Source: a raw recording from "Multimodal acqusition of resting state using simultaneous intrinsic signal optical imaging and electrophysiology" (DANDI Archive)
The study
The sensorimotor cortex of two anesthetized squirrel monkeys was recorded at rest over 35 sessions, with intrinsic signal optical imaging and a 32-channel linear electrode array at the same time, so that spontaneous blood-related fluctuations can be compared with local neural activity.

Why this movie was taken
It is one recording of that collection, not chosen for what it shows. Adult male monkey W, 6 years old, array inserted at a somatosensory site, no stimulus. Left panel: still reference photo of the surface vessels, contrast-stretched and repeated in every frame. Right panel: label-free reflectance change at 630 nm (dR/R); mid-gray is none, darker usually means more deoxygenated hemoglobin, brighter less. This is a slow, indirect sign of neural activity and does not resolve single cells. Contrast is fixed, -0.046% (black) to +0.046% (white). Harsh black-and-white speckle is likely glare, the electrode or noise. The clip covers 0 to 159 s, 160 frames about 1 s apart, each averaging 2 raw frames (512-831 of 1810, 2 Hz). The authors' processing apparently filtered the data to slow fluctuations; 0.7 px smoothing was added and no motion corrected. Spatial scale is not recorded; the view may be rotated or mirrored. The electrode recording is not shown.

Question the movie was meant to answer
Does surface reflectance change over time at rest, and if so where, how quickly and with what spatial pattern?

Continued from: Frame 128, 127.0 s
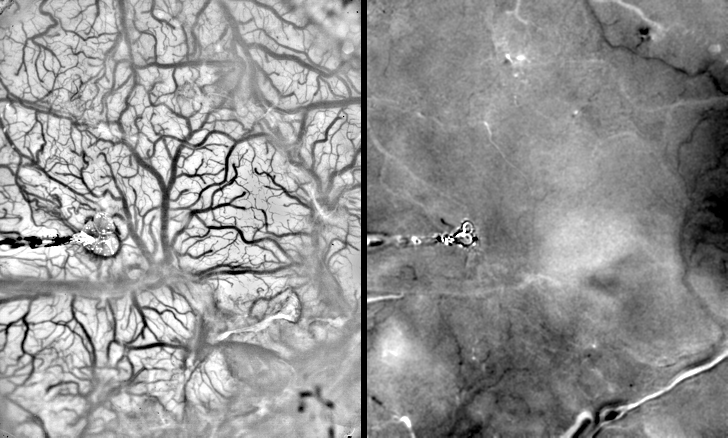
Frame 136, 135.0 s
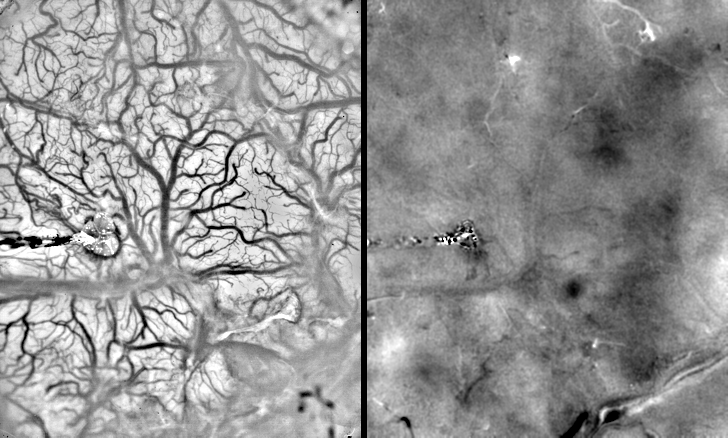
The cortex beyond the junction completes another half-cycle of oxygenation exchange. The bed beside the fork's base gains a surplus that peaks at 130–131 s, then collapses mostly between 132 and 134 s. Its edges follow the fork's stem and the junction branch, suggesting a vascular supply or drainage boundary, probably with inflow exceeding oxygen use inside it. The far-edge deficit and its dark branches fade by 132 s, and this bed turns bright by 134–135 s.

The opposition therefore persists, but the edge recovers before the fork-side surplus collapses. A lag of a few seconds fits staggered vasomotion better than the strict alternation I proposed. Between them, new deficits condense as separate foci, as does a small round one across the junction branch by 134–135 s. Local oxygen use or arteriolar constriction could produce these.

Across the trunk, a branch darkens most in its outer part at 130–132 s, then fades, while the nearby compact surplus weakens. The corner vessel's changing relief again suggests movement.

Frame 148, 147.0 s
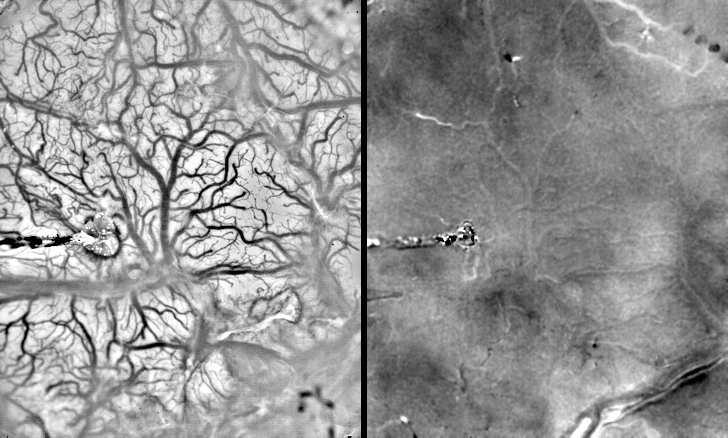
The capillary bed between the fork's stem and the distant vessel runs through a large, fast oxygen deficit. Several foci grow and merge by 137 s, the small round one included, and nearly fill the bed at 139 s, close to the contrast limit. The deficit weakens by 141 s, is mostly gone by 143 s, and gives way to surplus beside the distant vessel by 147 s. I earlier treated these foci as separate; they now look like early parts of one territorial event. Its edges again follow the vessels, supporting a shared supply or drainage domain. A regional activity burst with delayed inflow, or transient constriction, could cause it.

The far-edge bed stays bright through the deficit, then darkens by 145–147 s as its neighbour recovers, keeping the opposition. A solid dark branch there appears by 141–143 s, before the bed's darkening, so late drainage from that bed explains it poorly.

Across the trunk, tissue beside the junction goes from bright to dark by 147 s. Relief lines from 145 s make fine-vessel changes less secure.

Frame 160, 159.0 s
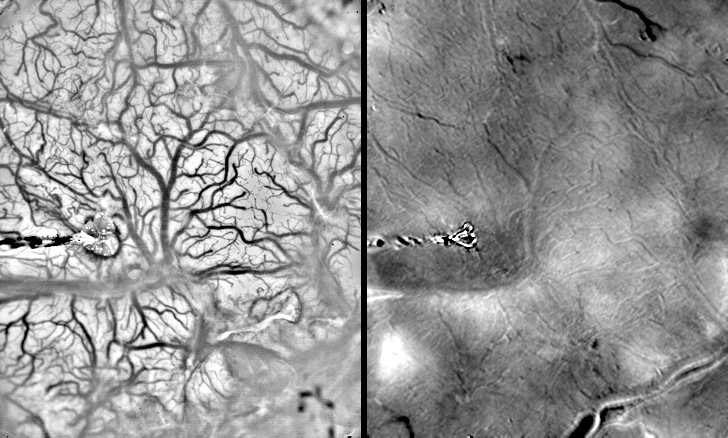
The capillary bed across the trunk goes through another full deficit-to-surplus cycle in place. A compact focus darkens to clipping between 147 and 149 s, is largest near 151 s, shrinks by 153 s and is gone by 155 s; the same tissue then brightens to the contrast limit by 159 s. This is the fifth deep deficit at almost exactly this spot, after those near 12, 33, 88 and 115 s, at irregular intervals of about 20 to 55 s. Such a fixed site suggests a stable unit, either the territory of one arteriole or a local neural module. Unlike the deficit that moved across the shaft, this one reverses where it formed, which fits an activity burst followed by inflow exceeding oxygen use, or an arteriole constricting and reopening; slow filtering may exaggerate the rebound.

The junction-side patch across the trunk also turns from dark to bright, mainly after 153 s. The strip beside the shaft does the opposite: darkening starts between the shaft tip and the fork by 151–153 s, then spreads along the still-bright strip by 157–159 s. The sharp contrast across the trunk supports separate supply or drainage domains.

The far-edge deficit peaks near 151–152 s and largely clears as the fork-side bed brightens, so their opposition weakens. Strong late relief lines make fine-vessel reversals unreliable. Resting oxygenation keeps shifting regionally to the end, but its neural share remains untested.

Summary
Neurons and glia consume oxygen, arterioles set local inflow, and veins collect the partly deoxygenated blood. At 630 nm, tissue usually darkens when oxygen use outpaces supply, although added blood volume also darkens it. Without a stimulus, this cortex kept moving between deficit and surplus in patches, measured against the rest of the view. One spot across the trunk fell into deep deficit five times, near 12, 33, 88, 115 and 151 s, and ended in surplus at 159 s. The largest deficit condensed across the shaft at 71–72 s, travelled away from the fork to the edge of view by 80–82 s with a clipped surplus trailing it, and faded by 92 s. Many vessels stood out bright at 88–92 s, perhaps partly through a focus shift; several trees then darkened by 97 s while the bed beyond the junction gained oxygen. From 112 to 135 s this bed and the far edge changed in near-opposite phase. The bed nearly filled with deficit at 139 s and recovered by 147 s. A narrow vessel along the fork, probably an artery, also swung between dark and bright. Local activity and vasomotion both remain possible causes.

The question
Partly. The movie clearly shows that resting reflectance changes locally, where and how fast. Soft-edged domains reverse over about 3–15 s, and some borders follow vessels. At 35 s compact and broad domains coexist; at 74 s one focus dominates; at 100 s the junction bed is bright while tissue across the trunk is dark; at 159 s the strip and the tissue across the trunk oppose each other. It cannot show changes shared by the whole field: every frame averages to nearly zero, so a uniform blood-pressure or breathing effect would be missing, and some opposition between regions is built in (PMC4923135). Sampled regions were about as often in step as opposed. Little faster than 0.1 Hz survives the filtering, so reversals quicker than about 5 s and cycle lengths near 10–12 s need care. Clipping hides the largest amplitudes, movement blurs fine-vessel changes, and no scale gives domain size. Without the electrode trace, the movie cannot show how much is neural.

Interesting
1. The deficit at 71–86 s moved, with a surplus following the same path. This could be spreading activity followed by inflow, or a travelling vasomotor wave. I am sure of the shift, unsure of the cause. Electrode recordings aligned to such events, plus multi-wavelength imaging separating oxygenation from blood volume, would test it.

2. Almost the same spot across the trunk had five deep deficits, irregularly spaced, with surpluses between them. It may be a functional module or the territory of one arteriole. I am sure it recurs. Stimulus mapping and an electrode there would test it.

3. Through the first 70 s, a thin tributary beside the shaft turned dark or bright about 2–4 s before the adjoining tissue swung the opposite way. An artery dilating before its bed is flushed, or narrowing before it is starved, would do this. The largest deficit followed only a faint change, and the order failed later, so I am moderately sure for the early swings only. The narrow vessel along the fork that this tributary joins also swings strongly in another recording from this animal. Angiography, diameter and flow imaging would test it.

